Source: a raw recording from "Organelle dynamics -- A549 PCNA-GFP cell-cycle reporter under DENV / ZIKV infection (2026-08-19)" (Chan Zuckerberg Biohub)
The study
An archive of live A549 human lung adenocarcinoma cells carrying endogenously tagged PCNA-GFP, a reporter of DNA replication foci and so of S phase. Cells were left uninfected (well B2) or infected at MOI 5 with dengue virus (well B3) or Zika virus (well B4), with 25 fields per condition and 70,000 cells seeded per well. They were imaged in 3D on the mantis correlative label-free and light-sheet microscope.

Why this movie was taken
It is one of 25 fields of the dengue well, recorded as part of the collection and not chosen for what it shows. Left panel: PCNA-GFP fluorescence (white). Right panel: label-free phase of the same field, one plane. 67 frames, 30 min apart, from 5 h to 38 h after infection; 0.227 µm per pixel. Fluorescence is a projection that may not span the cells' whole depth, shown with gamma 0.55 and fixed contrast; the brightest parts can saturate. Bleaching, drift and focus are uncorrected. No channel reports which cells are infected, the virtual stains are not shown, and fields of one well can overlap.

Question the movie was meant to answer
In a dengue-exposed culture, how do PCNA-GFP signal, cell division and cell appearance behave over time, if they change at all, and how does this compare with the uninfected and Zika wells?

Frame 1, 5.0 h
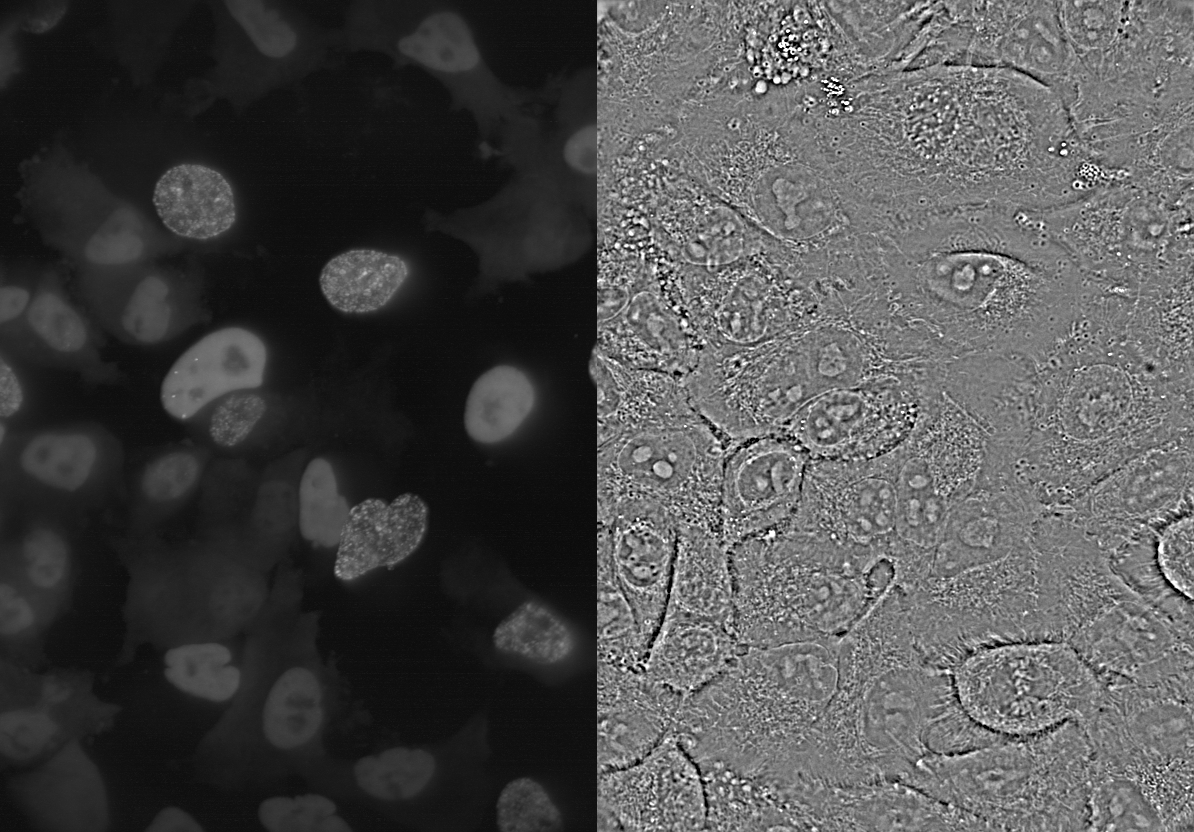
These are A549 lung carcinoma cells, adherent and near-confluent, each carrying its own cell-cycle readout. PCNA is the sliding clamp that holds DNA polymerase on its template: outside S phase it is spread through the nucleoplasm, and during replication it concentrates into foci whose pattern shifts as S phase proceeds. Dengue, by contrast, replicates its RNA on remodelled ER membranes in the cytoplasm, so any effect on nuclear PCNA or division would probably be indirect, through stress, innate signalling or viral proteins, although dengue NS5 can enter the nucleus to a degree that depends on serotype (PMC5021334). The movie tests whether such effects appear by 38 h.

At 5 h the culture is asynchronous. Several nuclei, including the round, oval and heart-shaped ones, are filled with fine foci and are in S phase. A large kidney-shaped nucleus is mostly diffuse with a few sharp spots, probably finishing replication near G2. Other nuclei are smooth, with PCNA excluded from nucleoli: G1 or G2. One rounded cell, tethered by retraction fibres, has material aligned across its middle in phase, probably a metaphase plate.

Some cells with clear nuclei in phase, including one very large one, show almost no PCNA-GFP, so reporter level varies and a dark nucleus need not mean no replication. Most cells are spread and intact; a vesicle-filled clump is possibly a dying cell. Nothing here identifies infected cells.

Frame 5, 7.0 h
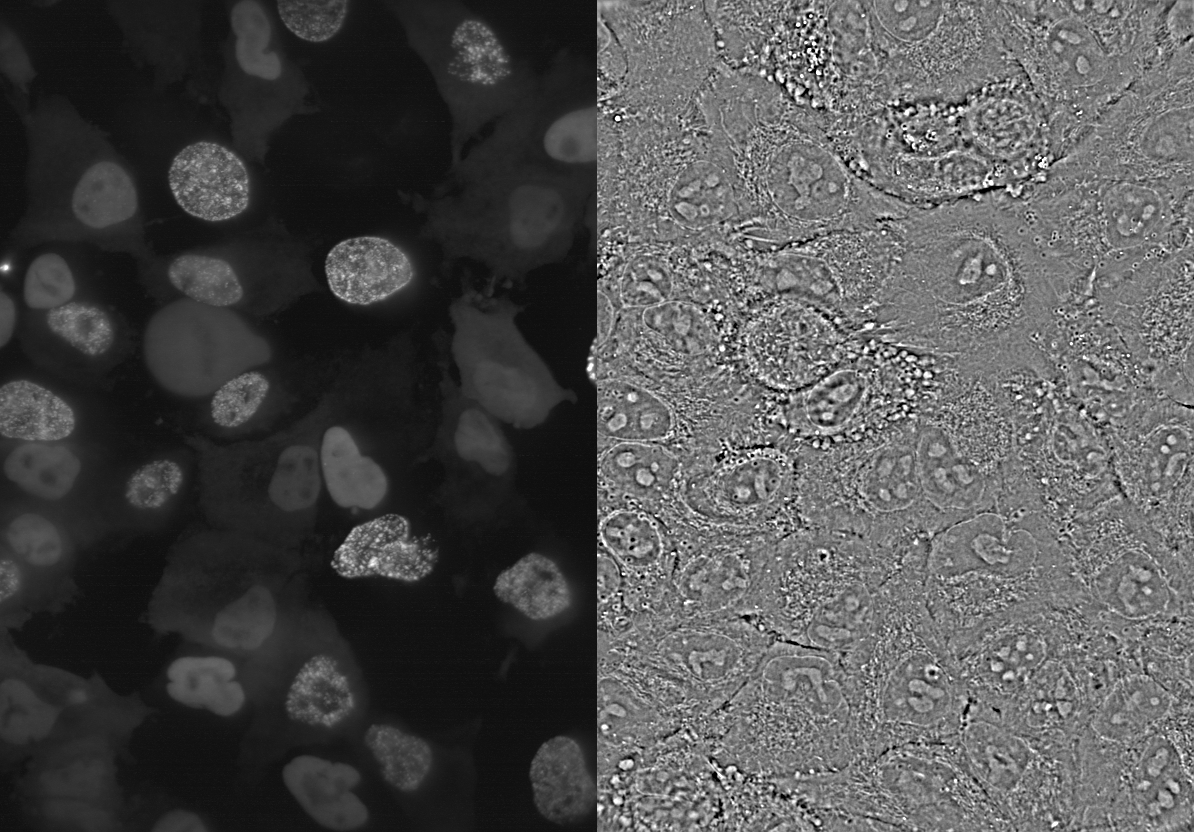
The culture is cycling actively in both directions: cells are dividing while others start replicating, so nothing here suggests an arrest by 7 h. The large kidney-shaped nucleus lost its last sharp PCNA foci by 6 h, stayed smooth through 6.5 h, then released PCNA through a rounded cell with no nucleolar shadows. That is nuclear envelope breakdown at mitotic entry, supporting the end-of-S reading and implying a short G2. A bright, smooth nucleus did the same by 5.5 h, and its two daughters were respreading from 6 h. The presumed metaphase cell split by 5.5 h, confirming that call. The very large, GFP-poor cell rounded, then blebbed into several lobes, probably an irregular, perhaps multipolar, division.

Meanwhile several smooth nuclei gained foci at different times, as clamps loaded at replication sites on G1–S entry. The round and oval nuclei stayed in S phase. The heart-shaped one also kept replicating while its outline became ragged, cause unknown.

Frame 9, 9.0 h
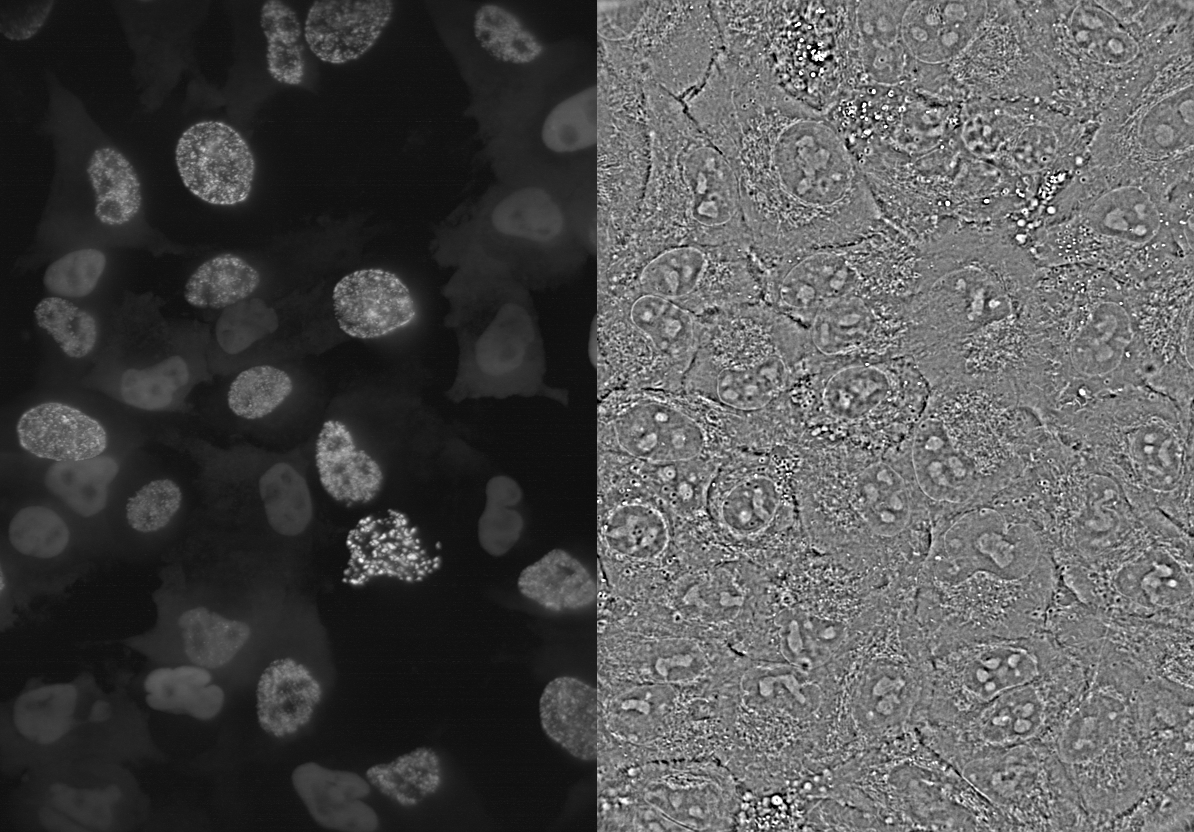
Cells keep completing mitosis and entering S phase, so the cycle is still running in both directions at 9 h. The rounded cell that had released its PCNA split in two by 7.5 h. Its daughters flattened, and by 8.5–9 h their dim, smooth nuclei were re-forming with nucleolar shadows, as PCNA was re-imported into G1 nuclei. The bright bilobed nucleus, smooth at 7.5 h, was packed with foci by 8 h, consistent with many origins firing within one frame interval. Two other smooth nuclei also entered S.

The very large, GFP-poor cell has respread, favouring mitotic exit over death, and phase shows several small nuclei taking shape in it, which supports the multipolar division suspected earlier.

The heart-shaped nucleus is the exception: its diffuse PCNA fades, leaving coarse, scattered foci by 9 h. Phase still shows a lobed nucleus with a nucleolus there, arguing against apoptotic fragmentation. Late S, replication stress or leakage through a damaged envelope could explain it; with one cell affected, dengue cannot be blamed.

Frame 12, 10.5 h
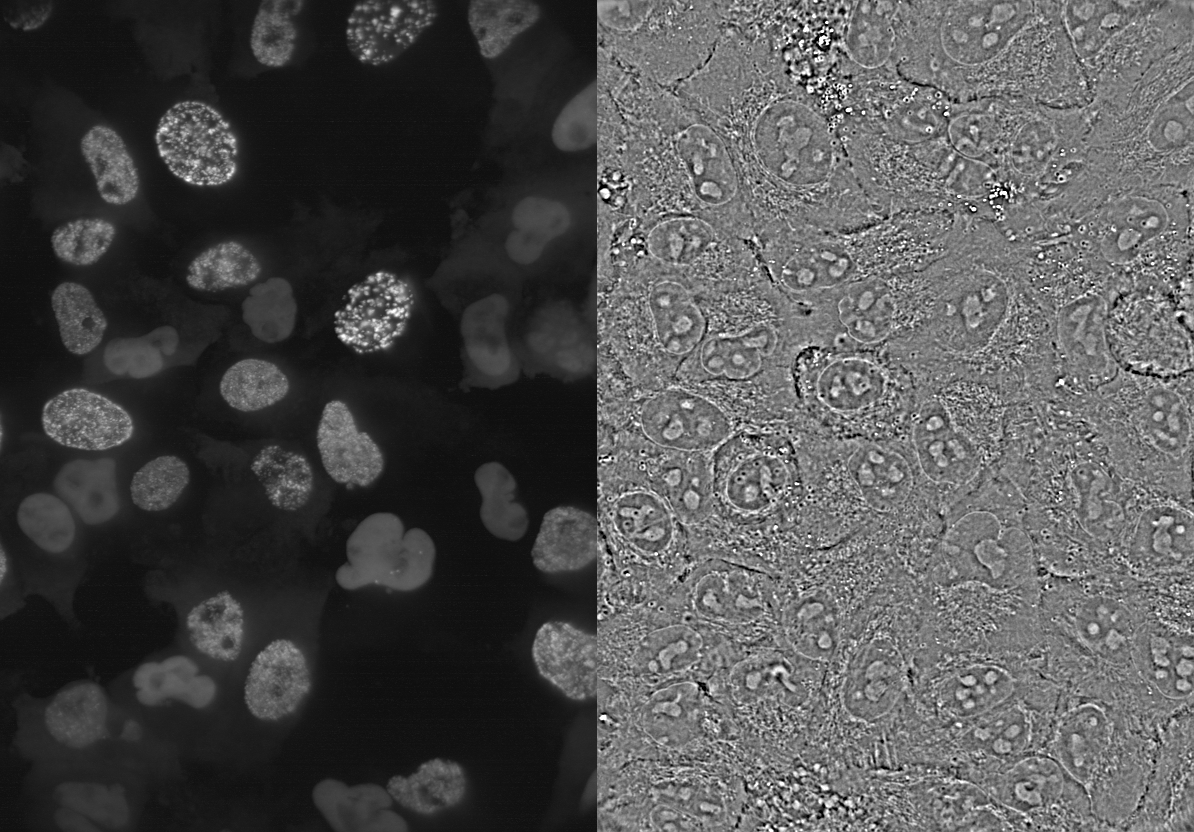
Replication is running to completion in one cell while it starts in others, so the S-phase programme is intact at 10.5 h. The heart-shaped nucleus settles its puzzle: its coarse PCNA foci became fewer and larger by 9.5 h as a diffuse pool returned, leaving only specks by 10 h in a smooth, lobed nucleus. That fits late S ending in G2, with clamps concentrated on the last, probably heterochromatic, regions and then released. The signal's retention in the nucleus argues against the damaged-envelope leakage I raised, though replication stress is not excluded.

The round and oval nuclei and one at the field's edge have coarsened from fine to large, separate foci, advancing toward late S. Three smooth nuclei gained foci between 9.5 and 10.5 h, so G1–S entry continues.

A rounded cell with diffuse PCNA appeared at the field's edge by 10 h, probably in mitosis. Two other compact cells with raised margins keep intact, focus-filled nuclei, so they are replicating rather than dividing.

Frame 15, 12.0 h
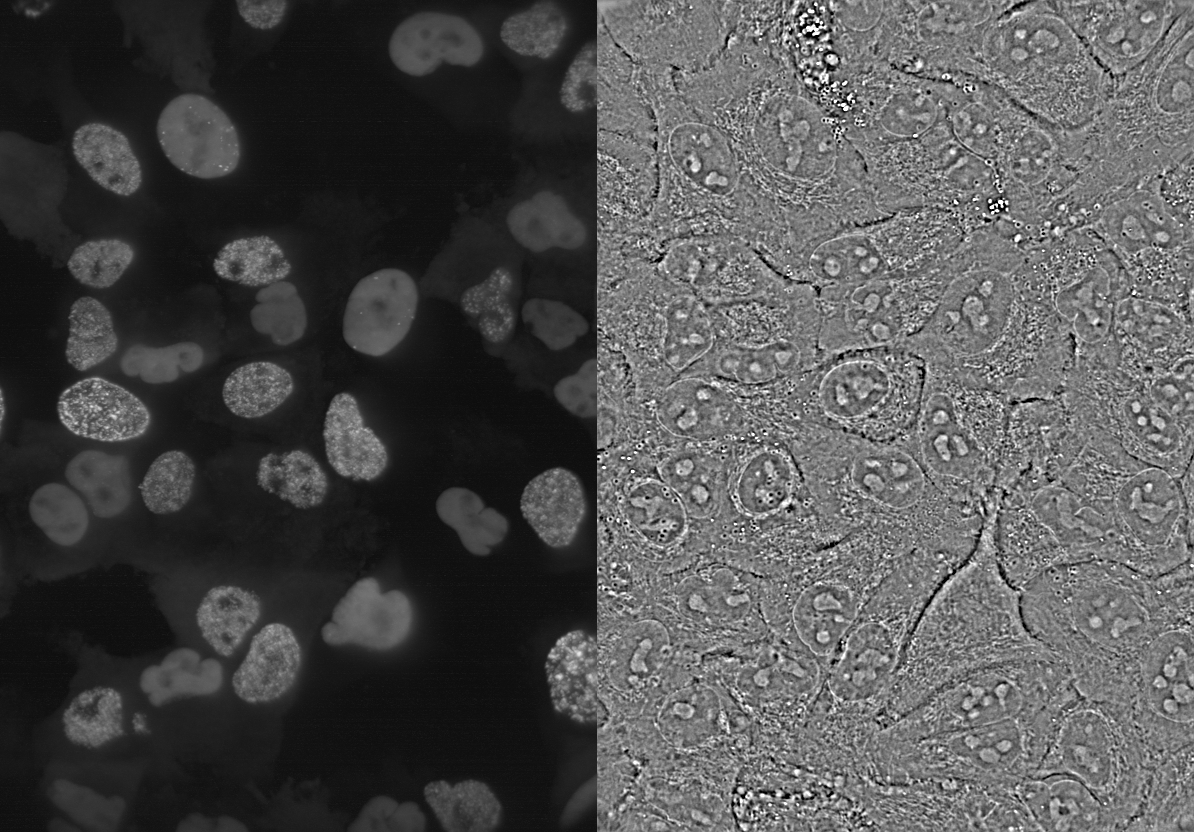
Several nuclei finish replicating while others start, so both S-phase boundaries remain active at 12 h. Coarse PCNA foci collapse into a smooth nucleoplasmic pool in the top-edge nucleus by 11 h, the oval one by 11.5 h and the round one by 12 h, leaving at most peripheral specks. The oval nucleus shows an intermediate, with fewer foci and a rising diffuse pool, as clamps unload from the last replicating regions. The lower edge nucleus is now coarsening into late S.

The rounded cell at the edge has divided: two smooth daughter nuclei appear by 11 h, confirming mitosis. Its neighbour gains foci by 12 h, and another nucleus does so by 11 h; the small PCNA-positive body beside the latter is probably a micronucleus.

The heart-shaped nucleus has lost its specks. Its cell has drawn into a tapered shape and its nucleoli have faded in phase, yet PCNA remains nuclear: probably prophase, with the envelope still intact. No dengue-specific effect is evident.

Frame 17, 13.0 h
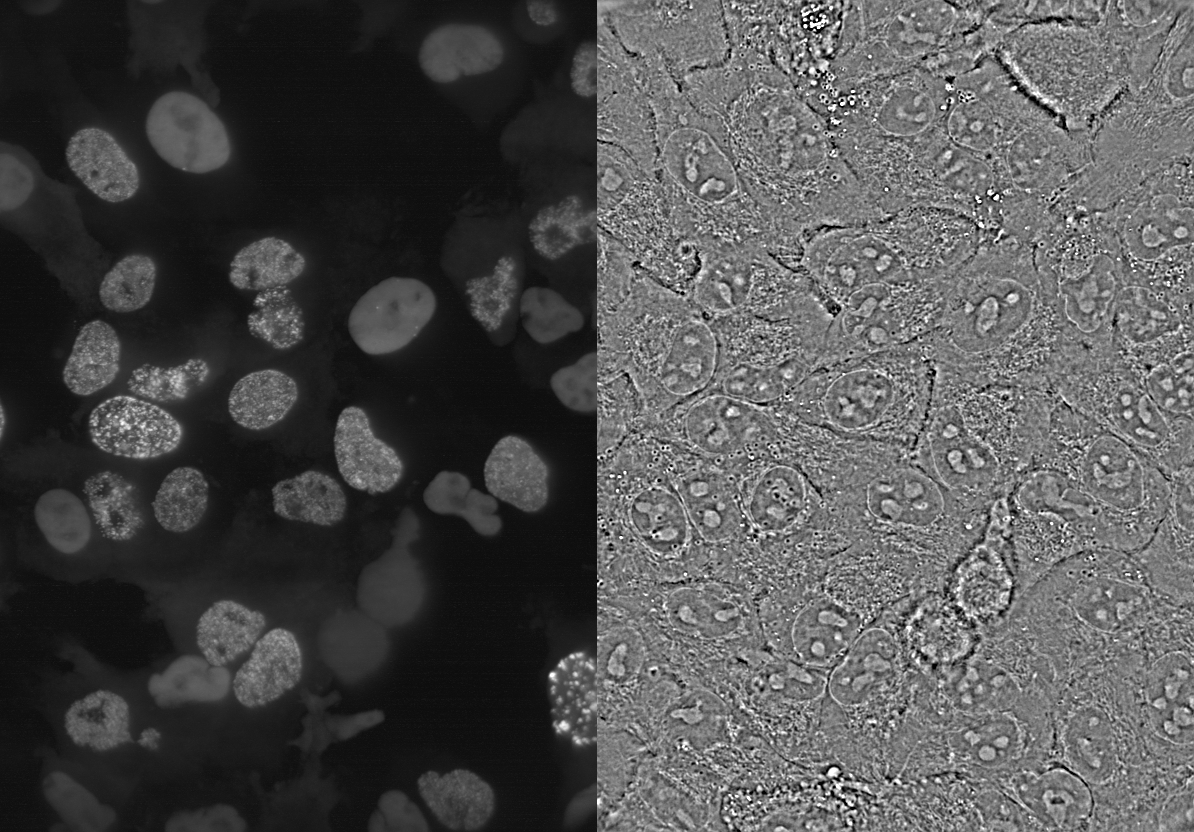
The heart-shaped cell completes mitosis, confirming the prophase call: its late-S oddities did not stop it from dividing. By 12.5 h its nuclear envelope had broken down, and PCNA filled the rounded cell except for a faint darker band, probably the chromosome plate. By 13 h two touching daughters have formed, one tapering into a tail. PCNA is still diffuse in both, so import into re-formed nuclei is not yet evident.

A second cell may be following: near the top edge, a cell with a smooth PCNA nucleus has retracted from its neighbours and its nucleoli have faded in phase, the same appearance the heart-shaped cell had at 12 h.

G1–S entry continues, with four smooth nuclei gaining foci, two clearly by 12.5 h and all by 13 h. The lower edge nucleus now holds fewer, larger foci, deep in late S, while the round nucleus has lost its last specks and is probably in G2. Nothing yet suggests arrest.

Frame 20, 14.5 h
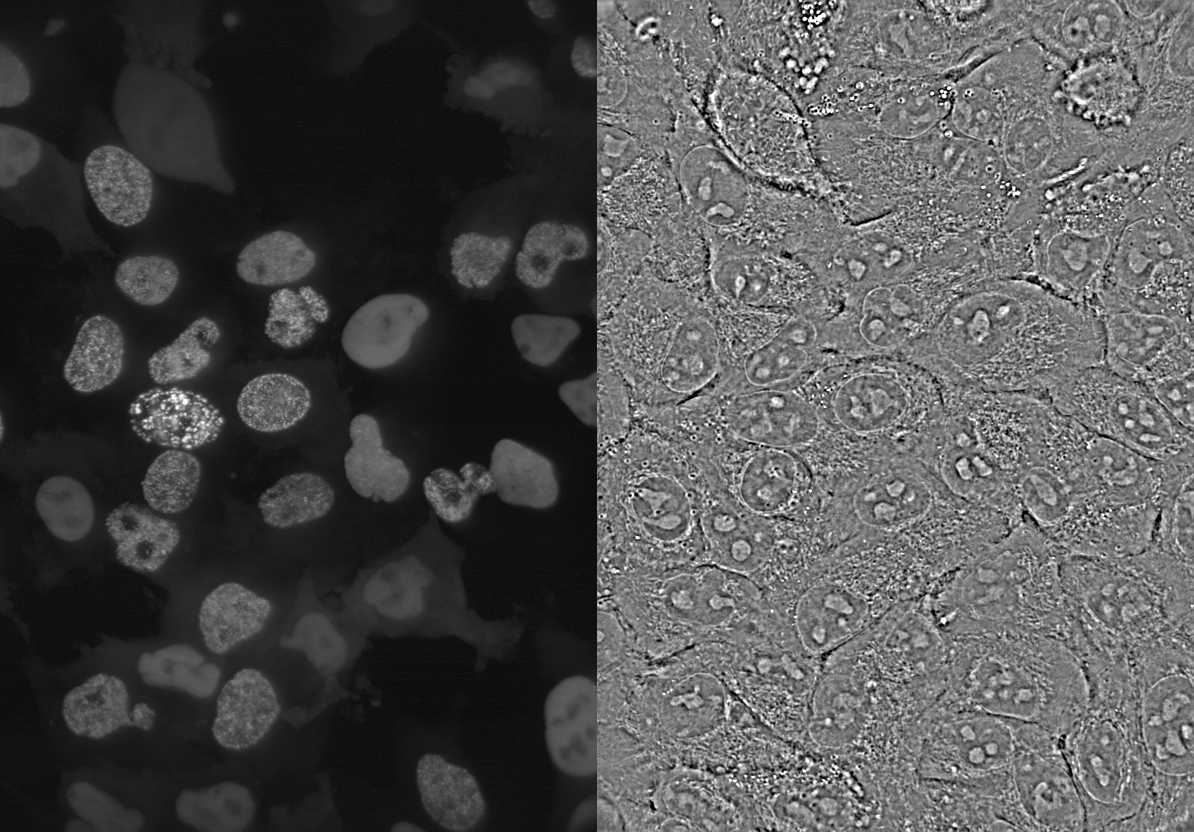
The cycle keeps running on both sides of mitosis. The retracted cell near the top edge confirms the prophase guess: by 13.5 h it was rounded with diffuse PCNA, and by 14.5 h a blebbing, respreading cell there has PCNA back in a nucleus. Its presumed sister is unclear. The round G2 nucleus has also broken down by 14.5 h, about 2.5 h after losing its foci. Both heart-shaped-cell daughters flatten and re-import PCNA from 13.5 h into dim, irregular nuclei.

Replication also turns over. The lower edge nucleus lost its large foci within one frame, by 13.5 h, as its last clamps unloaded. The dim bilobed nucleus gained foci by 13.5 h, entering S. A bright oval nucleus coarsens toward late S, while another gains a foci-lined rim, typical of mid-S perinuclear replication.

Two adjacent nuclei fade from fine foci toward smooth without a visible coarse stage. S exit or slowed replication could explain this, and it does not by itself implicate dengue.

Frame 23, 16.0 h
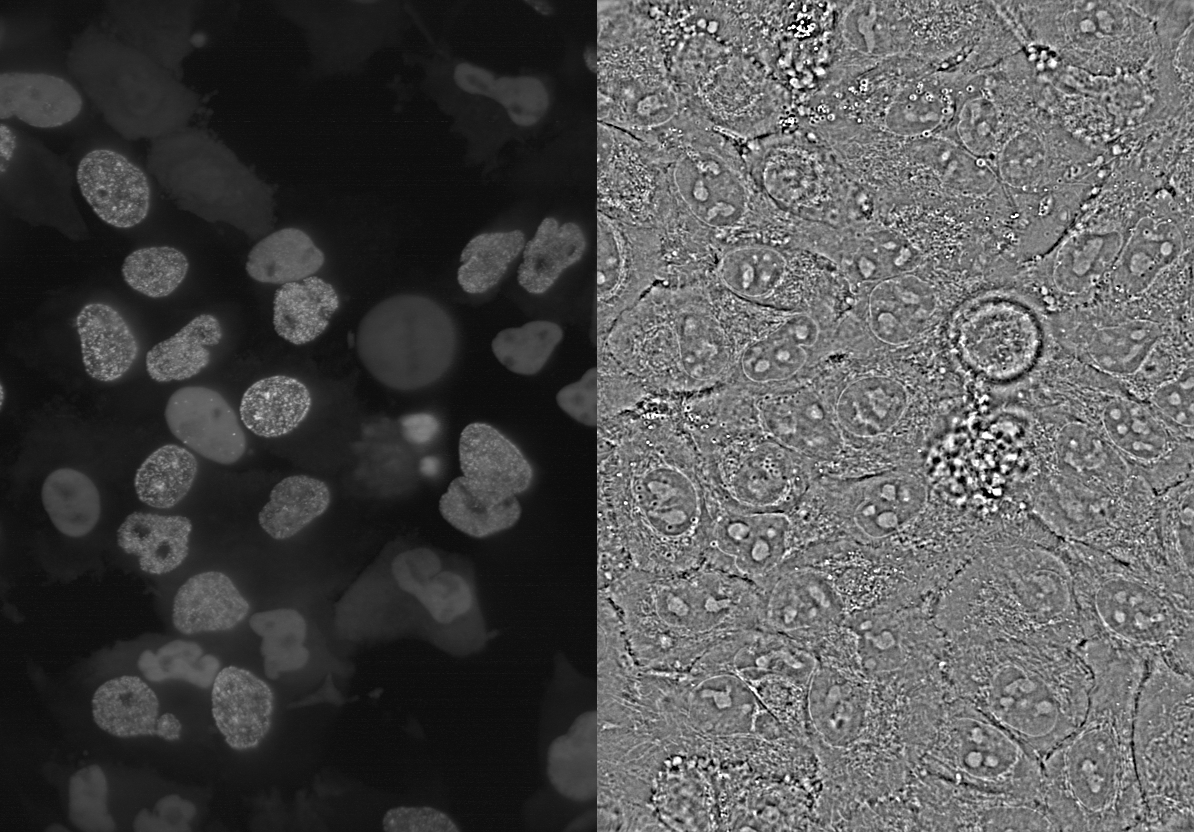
The first clear interphase death appears while the cycle keeps running around it. The pear-shaped nucleus is the formerly bilobed one that entered S by 8 h and lost its fine foci by 14 h without coarsening; smooth and intact at 15 h, it had shrunk and brightened by 15.5 h as its cell rounded into a mass of blebs. By 16 h PCNA sits in two compact bodies beside dim, blebbed remains. Such fast condensation and fragmentation suggests apoptosis; one death in a culture with no infection marker cannot be pinned on dengue.

Just next to it, the oval nucleus that finished S by 11.5 h released its PCNA by 15.5 h, a G2 of about 4 h, and at 16 h the round cell shows a dark central band, probably the metaphase plate excluding PCNA. The formerly round G2 nucleus's cell divided by 15 h; its daughters respread, but PCNA remains largely diffuse, so re-import is not yet clear.

The late-S nucleus dropped its large foci between 15 and 15.5 h, leaving a few specks as its last clamps unload. Its rim-lined neighbour gains larger internal foci, moving later into S. The nucleus that faded beside the pear-shaped one regains its fine foci by 16 h, so it has probably resumed replication rather than entered S anew.

